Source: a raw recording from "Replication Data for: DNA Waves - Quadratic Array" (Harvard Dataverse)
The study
The authors push solutions of purified, fluorescently stained DNA by pressure through a square array of fixed micropillars and film them by widefield fluorescence. DNA length (1 to about 166 kbp), concentration, buffer and pressure vary between recordings. Nothing is alive or enzymatically active, and single molecules are not resolved.

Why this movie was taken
It is one of four recordings that split the emission by polarisation. Phage lambda DNA (48.5 kbp), 400 ng/uL in 5x TE with beta-mercaptoethanol (inferred 3%), is driven at a nominal 25 mbar; when pressure was switched on or off, and the flow direction, are unknown. Grey is DNA-bound dye (YOYO-1 per the paper); brightness roughly follows local DNA amount and illumination. Pillars (about 18 µm pitch) and walls are dark. Left and right halves are the same field in two polarisations (+45 and -45 degrees to the array's long axis; which is which is unknown), and their difference reports DNA orientation. The channel lies diagonally. 10x, about 1.60 µm/pixel (inferred); 225 frames, 42.1 ms apart, 25.24 to 34.68 s of a 60 s recording. Pairs of raw frames are averaged; contrast is fixed for this movie, gamma 0.8. Fluid can pass several pillars between frames.

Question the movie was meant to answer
How are DNA amount and orientation distributed across the array at this pressure, and do they change over time?

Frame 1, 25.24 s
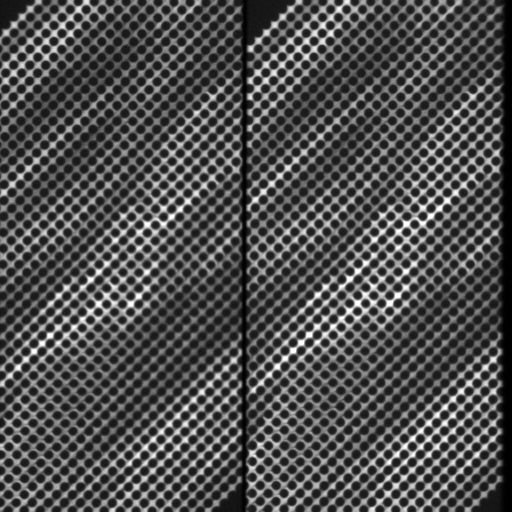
Long DNA molecules in crowded solution are being pushed through a square lattice of pillars whose rows follow the channel. At 400 ng/µL, lambda DNA is about four times above the concentration at which relaxed coils, about a micrometre across, begin to overlap (PMC10893274). The chains therefore interpenetrate and probably entangle at least weakly, making the fluid viscoelastic. Flow squeezing between and around pillars can stretch the chains, while thermal motion recoils them; stored elastic tension can feed back on the flow. In other square pillar arrays, fast flow of such solutions produced device-scale DNA waves (PMC10893274). YOYO-1 intercalates with its dipoles roughly perpendicular to the helix axis. Because the two polarisations lie at +45 and -45 degrees to the array, chains tilted to one side should emit unequally, whereas random coils, and chains aligned exactly along the channel, should emit equally into both.

The DNA is already unevenly distributed: rich bands several pillar rows wide run along the channel beside depleted ones, and the central rich band has abrupt, stepped ends rather than continuous edges. Nearly the same pattern appears in both polarisations, so local DNA amount dominates it; smooth illumination differences could not make such sharp borders. Any tilt signal is only about one percent. One frame cannot show whether these bands are travelling, reforming or stationary, nor which way the fluid moves.

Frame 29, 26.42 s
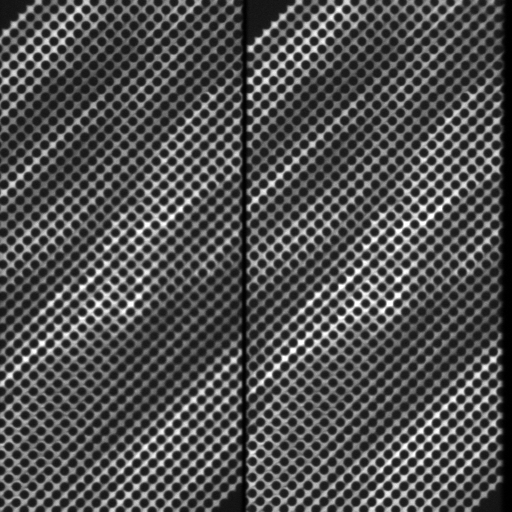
The DNA pattern is already creeping along the rows, all in one sense: the way the central band's stepped ends face. Over 1.2 s the abrupt lower end of that band advances about a third of a pillar spacing, roughly 6 µm, while an edge of a less rich region a few rows away advances about twice as far. The pillars themselves stay put and both polarisations show the same shifts, so it is the DNA that moves rather than the stage or the chain orientation.

Transport is needed to explain this. Diffusion of overlapping lambda chains would blur the borders in both directions and far more slowly, and a deposit stuck to the pillars would not move. The simplest reading is that the solution is being pushed slowly along the channel and carries its uneven DNA with it; a slow elastic pattern through which molecules pass faster is the alternative. The common sense of drift is probably the flow direction, although the recording does not state it.

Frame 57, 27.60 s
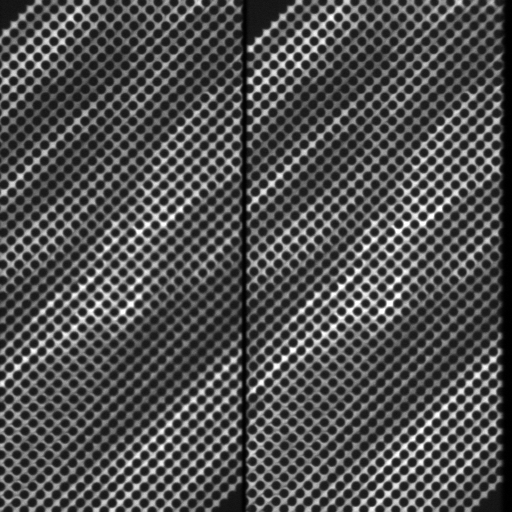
The DNA keeps creeping the same way, and its lanes do not move together. After 2.4 s the central band's lower end has advanced about 0.7 of a pillar spacing, or 13 µm, while the edge of a less rich region several rows away has passed a full spacing. Neighbouring rows therefore slide past one another at different speeds, which stretches the pattern along the channel. Richer solution is more viscous, so pressure probably drives it more slowly than the depleted lanes beside it.

The band edges move smoothly. Brightness in single gaps varies by only about one percent from frame to frame, without memory, as expected from camera noise. There is thus no sign of chains repeatedly stretching and recoiling at the band's edge, or of patches rushing past between frames. Both polarisations shift alike, so DNA amount is being carried while its tilt shows no broad change.

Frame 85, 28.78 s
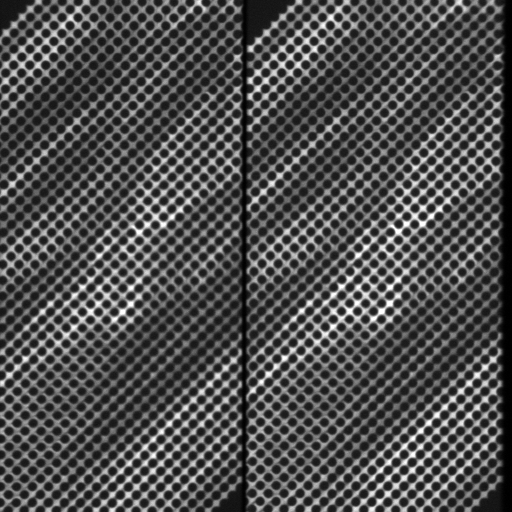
The DNA pattern has now crept far enough to count in pillars: after 3.5 s the central band's lower end is just over one spacing, about 19 µm, farther along its rows. At the band's upper step something different happens. The step stays near the same pillars while DNA there becomes nearly a tenth brighter and the stretch just ahead dims by about as much, so a notch begins to part the band's two bodies. DNA is probably leaving ahead faster than it is replaced across that notch.

The DNA also differs in how it fills the lattice. In depleted lanes, and in some bright ones such as the band near one wall, it lies in streaks along the open paths, while the gaps between successive pillars within a row hold only about half as much as the equally narrow necks beside them. In the central band and the moderately bright regions next to it, both kinds of gap are nearly equally filled, giving a crosshatch. Filling therefore does not simply follow DNA amount. In other arrays, DNA-poor dead zones form in sheltered spots as flow starts (PMC10603618), which may be what the streaked lanes show; weaker flow past the gaps or cross-flow could keep the others filled.

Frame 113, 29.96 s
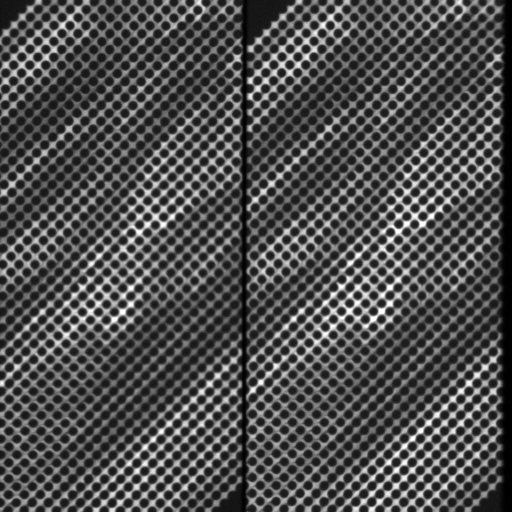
The DNA continues its one-way creep: after 4.7 s the central band's lower end has advanced about 1.4 pillar spacings, or 26 µm, at a steady 5-6 µm/s. Ahead of the band, the bright streak fades along its open path while the gaps between successive pillars gain DNA, so a streaked stretch is turning crosshatched. Diffusion into those gaps should take tens of seconds or more, so more evenly filled solution arriving from upstream is the likelier cause. DNA at the upper step is now about an eighth brighter than at the start, and the notch ahead of it deepens.

The chains show no matching change in tilt. The overall balance between polarisations stays constant within about 0.2 percent. In other work the relaxation time of this DNA was 1.43 s (PMC10893274), so at these speeds a chain takes one or a few relaxation times to travel from pillar to pillar and can largely recoil on the way. If the creep is the flow, nearly relaxed coils are expected. Alignment exactly along the channel would not show in this pair of polarisations, so it cannot be excluded.

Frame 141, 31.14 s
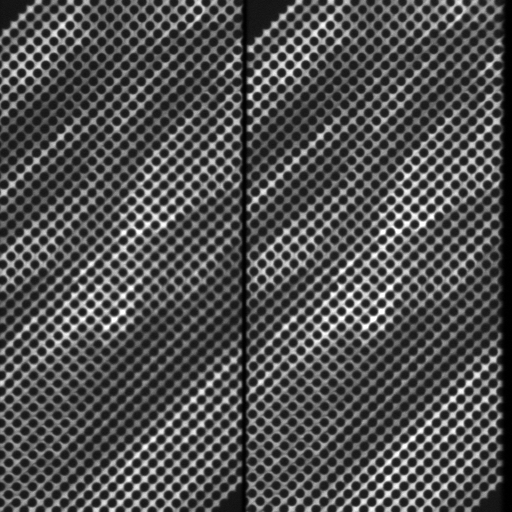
The DNA moves at speeds that depend on how much of it there is. After 5.9 s the central band's lower end has crept about 1.8 pillar spacings, or 32 µm, near 5.5 µm/s, while features in a depleted lane have travelled more than twice as fast, near 13 µm/s. All rows drift in the same sense. This is what slow pressure-driven flow of a fluid with patchy viscosity should do: chains overlapping more densely resist harder, so the rich bands lag and thinner solution slips by in the lanes between them.

No faster motion is visible beneath the creep. If solution were passing several pillars per frame, near a millimetre per second, variations in DNA along a row should flicker past the gaps; instead fine and coarse features within the depleted lanes move together as continuous slanted tracks. The molecules are therefore probably travelling with the pattern, although a perfectly uniform fast stream would leave no trace. Stopped flow does not fit.

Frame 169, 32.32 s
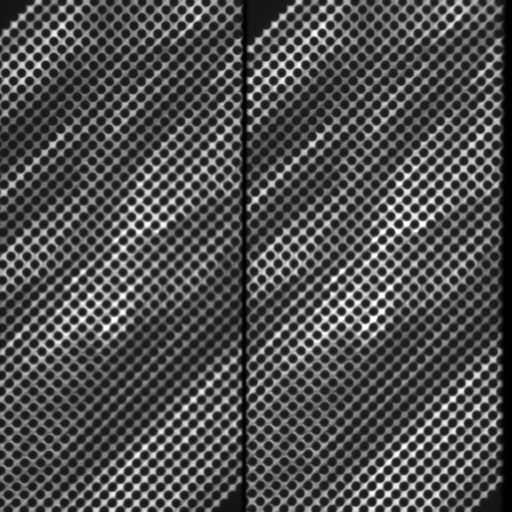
The DNA is being redistributed as it creeps. After 7.1 s the central band's lower end has advanced about 2.2 pillar spacings, or 40 µm. The upper step has stayed near its original pillars and now holds about a sixth more DNA signal than at the start, while the notch ahead of it has lost more than a fifth. The central rich band is thus separating into two bodies, the lower one moving away from the upper.

Nearby, a crosshatched, moderately bright region is entering rows that were depleted, where brightness has begun to rise. Across the whole field the signal stays within one percent, so these local gains reflect DNA moved along the array rather than DNA steadily captured on the pillars. Unequal speeds could do this: where faster solution runs up behind slower, denser solution, DNA piles into an abrupt step, and where the solution ahead pulls away, it thins. Elastic stress could sharpen such a step, but nothing here reports stress directly.

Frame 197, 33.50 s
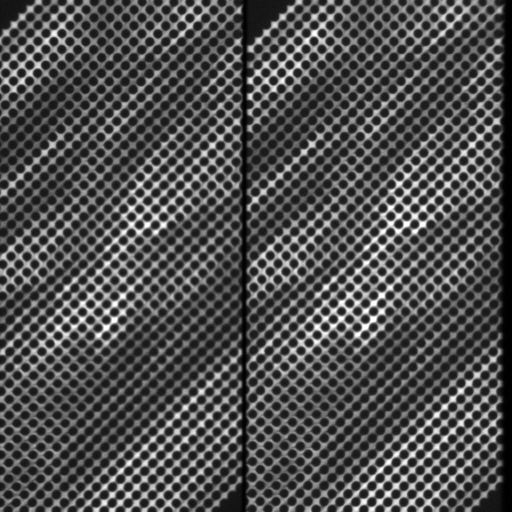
The DNA keeps creeping, and the central band's lower end is now about 2.7 pillar spacings, or 48 µm, beyond its starting place after 8.3 s, near 6 µm/s. The crosshatched region beside the central band pushes on into a formerly depleted stretch, whose brightness has risen by about a third since 31 s. The upper step remains bright and nearly in place, with a dark notch ahead of it.

The stained DNA shows no net field-wide dimming: its signal has stayed within one percent throughout. That says bleaching is negligible, but it does not measure flow, because at these speeds most molecules remain under illumination for the whole interval and the beta-mercaptoethanol probably protects the dye. The evidence for flow is instead the shared, one-way drift of every band edge. With both polarisations drifting alike and their overall balance unchanged, there is no sign that the chains are becoming more tilted.

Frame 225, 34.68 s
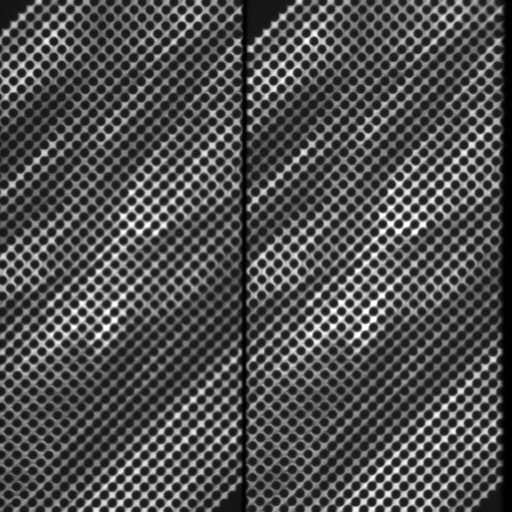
The DNA pattern has been carried visibly along the array by the end of this segment. In 9.4 s the central band's lower end advances about three pillar spacings, or 56 µm, at a steady 6 µm/s, with the same displacement in both polarisations. The upper step does not follow: it brightens by roughly a fifth near the same pillars, while the notch ahead of it loses about a quarter of its signal, leaving two separate rich bodies. The bright streak ahead has faded, its gaps have filled, and crosshatched solution has moved into formerly depleted rows.

Over this window, then, DNA amount varies strongly across and along the array and changes by slow transport, fastest in the depleted lanes. The balance between polarisations barely alters, so the bands are differences in amount and not in tilt. Slow creep of a viscous solution explains most of this; the nearly fixed upper step suggests that DNA also accumulates locally where fast and slow regions meet, perhaps with help from elastic stress.

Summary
Crowded lambda DNA overlaps and probably entangles at least weakly, so flow through the pillars can stretch the chains and store elastic stress that feeds back on where DNA travels. At 25.24 s the DNA already forms rich bands beside depleted lanes, both following the pillar rows. The overall banding lasts to 34.68 s, but the whole pattern creeps along the channel in one sense.

The abrupt lower end of the central rich band shifts steadily by about three pillar spacings in 9.4 s, roughly 6 µm/s. Rich regions move at about 5-8 µm/s and depleted lanes at about 14-20 µm/s. Meanwhile the band's upper step stays near the same pillars, gains about a fifth in brightness and parts from the lower body across a deepening notch. A bright streak ahead of the band fades as its gaps fill. Shared drift argues against a fixed deposit or diffusion alone. Slow bulk creep, with denser solution lagging, is the likeliest cause; an elastic pattern in faster, uniform flow is not fully excluded.

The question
The movie largely answers for amount. Rich and depleted bands lie along the rows, vary across and along the array, and appear in both polarisations. They change slowly: the central band's lower end advances about 0.7-0.9 pillar spacing per interval between 25.24, 27.60, 29.96, 32.32 and 34.68 s. Faint features in the band near the opposite wall drift too.

For orientation the answer is partial. After registering the halves and correcting for gain, their normalised difference varies by only about 0.8 percent across the field, against 4-5 percent in a 1000 mbar recording of the same preparation, and the overall balance is constant within 0.3 percent. Chains are therefore hardly tilted, consistent with near-zero polarisation at low flow in other arrays (PMC10893274). Polarisations at +45 and -45 degrees cannot see alignment exactly along the channel. Two recordings, with unrecorded flow direction and speed, do not establish a pressure law.

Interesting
First, speed falls as DNA amount rises. I am confident of the correlation, less sure of the cause; higher viscosity of denser solution is the simplest. If the drift is the flow, chains move about one spacing per relaxation time (1.43 s, PMC10893274), giving a Deborah number near one, far below the roughly 100 needed for waves in triangular-pillar arrays (PMC10603618). At 25 mbar the gaps vary by about one percent between frames, as noise would; at 1000 mbar by several percent. Tracer beads or sparse, differently labelled lambda DNA would measure the flow directly.

Second, the central band's lower end becomes more abrupt ahead than behind, and the upper step accumulates DNA almost in place. Faster solution running into slower, denser solution could do this, with or without elastic stress. I am sure of the change, unsure of the mechanism. Repeating it with shorter DNA or lower concentration would test for elasticity.

Third, DNA filling switches locally: in the fading streak, the gaps between successive pillars go from holding half as much DNA as the necks beside them to about as much. Arrival of evenly filled solution from upstream is likelier than exchange in place. Photobleaching single gaps would separate these.

